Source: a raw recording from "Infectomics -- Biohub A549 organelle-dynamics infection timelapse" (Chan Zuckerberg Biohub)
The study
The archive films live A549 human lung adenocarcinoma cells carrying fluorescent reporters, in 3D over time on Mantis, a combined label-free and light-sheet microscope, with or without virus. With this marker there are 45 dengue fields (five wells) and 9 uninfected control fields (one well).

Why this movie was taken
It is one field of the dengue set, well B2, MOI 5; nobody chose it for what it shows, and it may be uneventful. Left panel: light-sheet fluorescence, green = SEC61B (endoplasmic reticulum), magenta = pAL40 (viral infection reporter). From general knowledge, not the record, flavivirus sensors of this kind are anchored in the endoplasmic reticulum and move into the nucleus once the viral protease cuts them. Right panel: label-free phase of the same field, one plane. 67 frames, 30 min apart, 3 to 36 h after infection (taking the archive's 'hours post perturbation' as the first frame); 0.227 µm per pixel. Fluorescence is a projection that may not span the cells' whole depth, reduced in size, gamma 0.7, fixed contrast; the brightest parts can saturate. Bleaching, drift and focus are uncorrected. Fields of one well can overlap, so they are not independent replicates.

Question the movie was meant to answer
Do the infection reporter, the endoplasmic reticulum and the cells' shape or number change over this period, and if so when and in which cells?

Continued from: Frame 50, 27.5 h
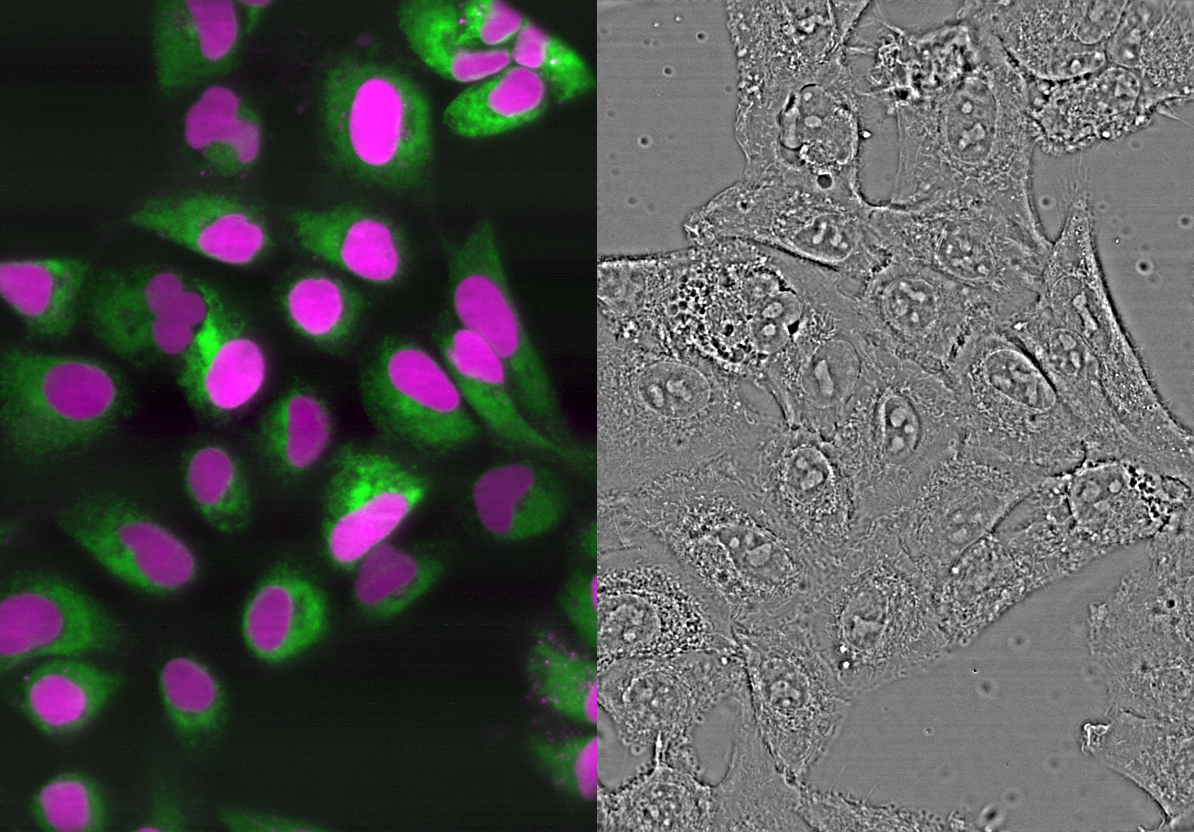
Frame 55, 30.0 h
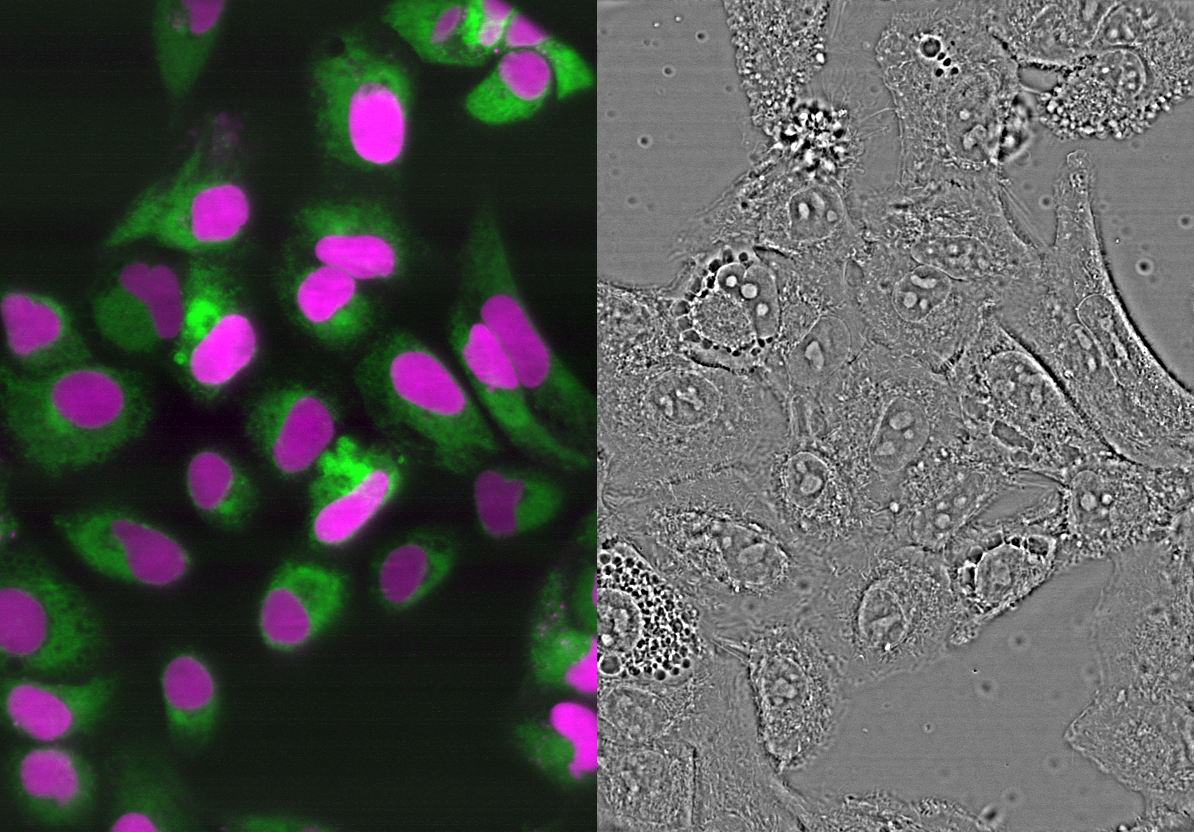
Cell damage now becomes more evident: another A549 cell dies and the ER reorganises in a third cell. The upper sister with the lobed, vesicle-ringed nucleus is intact at 28.5 h, but by 29.0 h it has collapsed into round, pAL40-containing bodies on retraction fibres, and these fade by 30.0 h. Such abrupt fragmentation without daughters fits apoptosis, though its link to dengue is unproven. With the earlier clump, both daughters of the topmost responder are now lost.

The dense SEC61B masses beside two bright nuclei, next to the central-left cell and above the lower gap, persist and become more rounded, one briefly a ring at 28.5 h. Viral convoluted membranes are a candidate, but so are ER stress or reporter overexpression. In the central-left cell, SEC61B instead draws into a smooth, weaker disc beside the nucleus by 30.0 h, as vacuoles are displaced to the cell's margin.

Vesicles enlarge into clear vacuoles in the broad left-edge cell; by 29.5 h the right-of-centre and a gap-edge cell have them too. Because both dim- and bright-nucleus cells vacuolate, this does not simply track pAL40. No division is evident.

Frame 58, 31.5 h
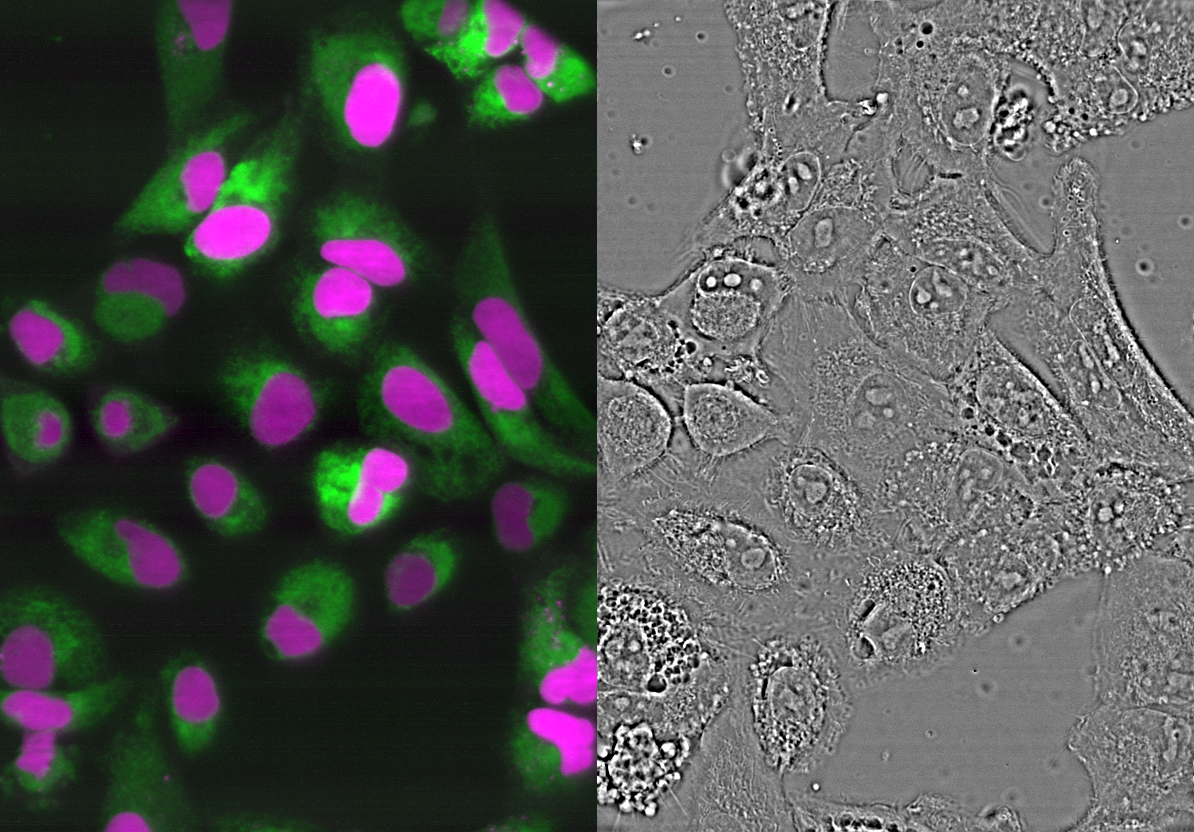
Division and damage now run side by side. A moderately pAL40-positive cell below the central-left cell divides: at 31.0 h its chromosomes align, pAL40 disperses and SEC61B surrounds a dark centre, and by 31.5 h two daughters have small, partly refilled nuclei.

The SEC61B masses in the two bright-nucleus cells persist and change shape, so they are sustained, mobile ER reorganisation. One stays with its cell as it migrates up to a neighbour, while its nucleus turns. The other lies against a nucleus pinched into two lobes; pAL40 stays nuclear, so this is deformation, not mitosis. Pressure from the ER or contractile forces could cause it, and a viral cause remains unproven.

At the lower left, a bright-nucleus cell becomes a bubbly, contracted mass between 31.0 and 31.5 h, its nucleus narrow and irregular. Blebbing death or acute vacuolation is likely. The gap-edge and central-left cells lose most marginal vacuoles, so vacuolation can reverse. No new nuclear pAL40 rise is clear.

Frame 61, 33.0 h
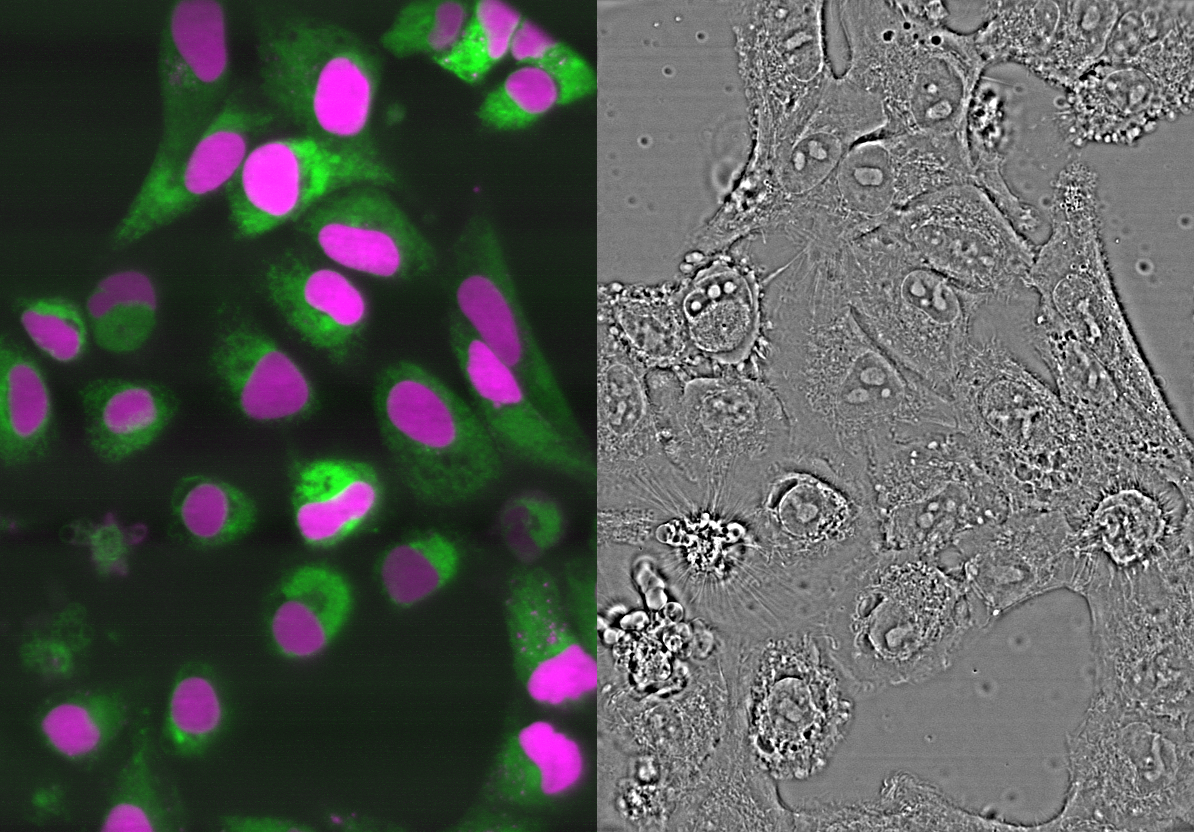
Cell death now becomes a cluster: three A549 cells at lower left break up within 1.5 h. The bubbly bright-nucleus cell fragments by 32.0 h, settling its fate as death. The broad, vacuole-filled left-edge cell and its granular neighbour, whose nucleus is indented by a vacuole at 32.5 h, both collapse into blebbed bodies by 33.0 h, the latter on long retraction fibres. Their nuclear pAL40 is largely lost, probably by leakage as membranes fail. Late infection is plausible, but toxicity or imaging stress is not excluded.

A surviving cell nearby opens a similar perinuclear vacuole. The dim-nucleus cell at the gap's right-hand edge, whose crowd of vesicles had receded by 28 h, rounds up by 33.0 h on retraction fibres. Its nucleus narrows and dims but is still outlined, which favours early death over mitosis, and suggests that losing vesicles did not mean recovery.

The recent daughters flatten and enlarge their nuclei. The two SEC61B masses persist, one again ring-like at 32.0 h, while the pinched nucleus becomes a single bean shape, confirming reversible deformation. No new responder appears.

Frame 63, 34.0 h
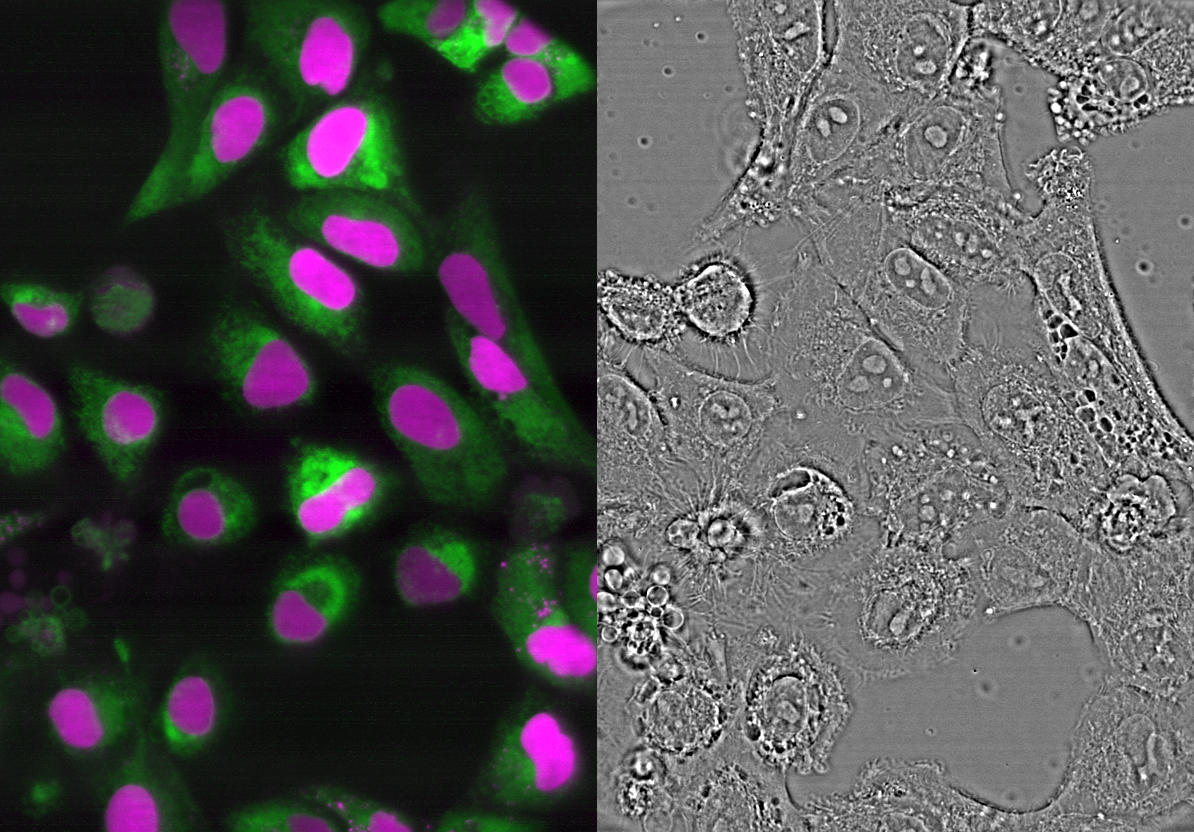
Stress and death continue to outpace division in these A549 cells. The gap-edge cell that had rounded up at 33.0 h turns lumpy by 34.0 h and loses most of both SEC61B and pAL40 without producing daughters, so it is almost certainly dying. At left, the central-left cell, with its dim nucleus beside the smooth SEC61B disc, stays spread until 33.5 h, then rounds on retraction fibres. Its pAL40 becomes faint and disperses as the nucleus fades, which could be mitotic entry or early death; the surviving disc and overall dimming make simple mitosis unlikely. Both cells had earlier filled with vesicles and then lost most of them, so shrinking vacuoles can precede collapse rather than signal recovery.

Vacuolation also resumes. Clear vacuoles swell in the right-of-centre long cells by 34.0 h and crowd the upper-corner cell's edge, while a lower-left survivor contracts around a granular rim. The perinuclear vacuole persists, bordered by SEC61B. Nuclear pAL40 remains high in the vacuolating long cells, so their nuclei still retain it.

The two dense SEC61B masses persist and no new responder appears.

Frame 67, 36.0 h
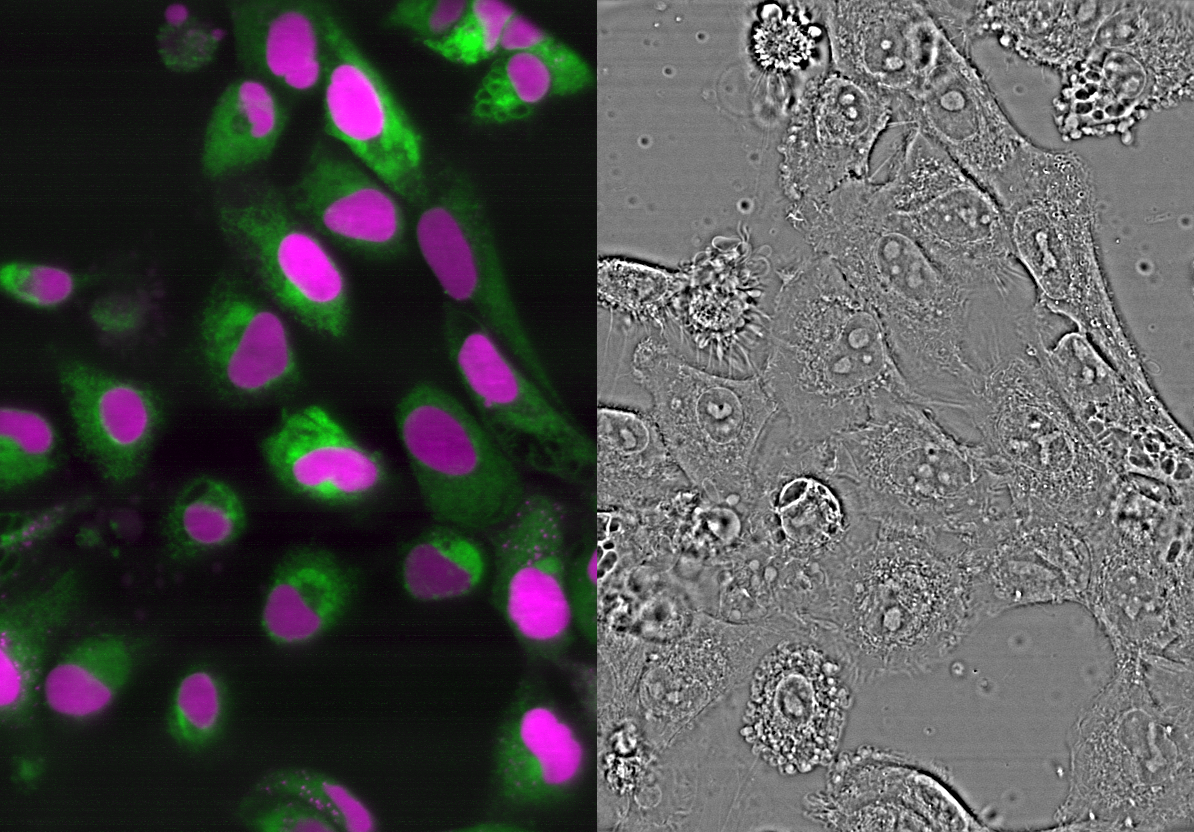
The A549 sheet ends with more cells under stress while most keep pAL40 in intact nuclei. The rounded central-left cell roughens by 35.0 h and blebs by 36.0 h, losing SEC61B and pAL40 without daughters, so death now looks far likelier than mitosis. At the top, a spread cell contracts after 35.0 h into a spiky ball with dispersed, dim pAL40 and small pAL40-containing bodies beside it, probably also dying.

Vacuolation advances unevenly. In the upper-corner cell, SEC61B becomes a honeycomb as ER is squeezed between marker-free vacuoles, and a similar pattern appears in the lower right-hand long cell. The tailed upper cell retracts, its nucleus pressed into a crescent by a round, SEC61B-poor body. A lower-left cell fills with vesicles, yet its granular-rimmed neighbour spreads again, so stress remains reversible in some.

No new responder appears. In three uninfected fields imaged alike, pAL40 stays mainly cytoplasmic and nuclei stay dim through 36 h, so the staggered nuclear gain here belongs to the infected condition and fits sensor cutting. Those fields also stay nearly confluent, with mitoses but no comparable clear vacuoles or fragmenting cells in the late frames examined, which supports, but with one control well does not prove, a viral link to the late damage.

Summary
These A549 cells carry pAL40, probably an ER-anchored sensor that dengue protease releases into the nucleus, and SEC61B, which marks the ER where the virus is translated. At 3 h nuclear pAL40 is weak and uneven, as in uninfected fields. From about 8 h it moves cell by cell: nuclei gain it while the cytoplasm loses it. By 15.5 h bright nuclei lie beside cells still holding cytoplasmic signal; the last two clear contrasts rise from about 15–17 h to 22–24.5 h.

Mitosis continues to at least 31.5 h, with a burst at 25–26.5 h. Division scatters pAL40, and daughters recapture it within about an hour, so it behaves as a soluble, import-competent pool. The ER stays broadly intact until dense SEC61B masses gather beside two bright nuclei by 23.5–24.5 h; they persist to the end. Vesicles build up from about 25.5 h and enlarge into vacuoles. At least eight cells collapse between 25.5 and 36 h, three of them at 32–33 h, yet most remaining cells have intact nuclei at 36 h.

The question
Largely answered for the reporter. The pAL40 left in the cytoplasm, relative to SEC61B, falls from about 0.7 at 3 h to 0.15 by 24 h, while the area of bright nuclear signal grows from about 2% to 13% of the field. Infected fields from two other wells do the same. In three uninfected fields the ratio stays near 0.6–0.7 and the area below 4%, so bleaching, leak or rising expression cannot explain the shift. A published dengue sensor of this design began moving at about 8 h in U2OS cells and not in mock cells (PMC9640912), matching the onset here.

The ER changes later and in few cells: dense masses from about 23.5 h, a smooth disc in one cell from 30 h and a honeycomb by 36 h. Shape changes from mitosis and migration run throughout, with vacuolation and collapse mainly after 25.5 h. Cell number roughly doubles by 27.5 h through division and immigration, then deaths offset gains. The controls checked show mitoses but no comparable vacuoles or fragmentation late on. They come from one well, may overlap, and no viral protein is imaged, so infection of each cell, and the cause of each death, remain inferred.

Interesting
1. Cells with high nuclear pAL40 still divide (15.5, 18, 25–26.5 h), and sisters often match in brightness. Infection may not block the cycle at once, and daughters may inherit released sensor, inflating counts of responders. Both daughters of the topmost responder are lost, at 25.5 and 29 h. The divisions are certain; each cell's infection status is not. Track lineages, then stain for NS3 or double-stranded RNA, with an uncleavable sensor.

2. Dense, mobile SEC61B masses persist beside two bright nuclei, one intermittently ring-like. Spots this compact were repeatedly detected in the infected fields and almost never in the uninfected ones. They could be convoluted membranes, stressed ER or overexpression artefacts. The reorganisation is fairly certain, its cause unknown. Correlative electron microscopy, NS3 staining and mock cells matched for SEC61B level would separate these.

3. Shrinking vacuoles need not mean recovery: the gap-edge and central-left cells lost most of theirs by about 28 and 31.5 h, then rounded and collapsed at 33–36 h. SEC61B borders the vacuoles at 36 h. They could be swollen ER, as in the paraptosis-like death reported for Zika (PMC6971992), or macropinosomes or endolysosomes squeezing the ER aside. Vacuolation is certain, its origin and viral cause are not. Test with dextran uptake, a lumenal ER marker, LAMP1 and more uninfected wells under the same illumination.

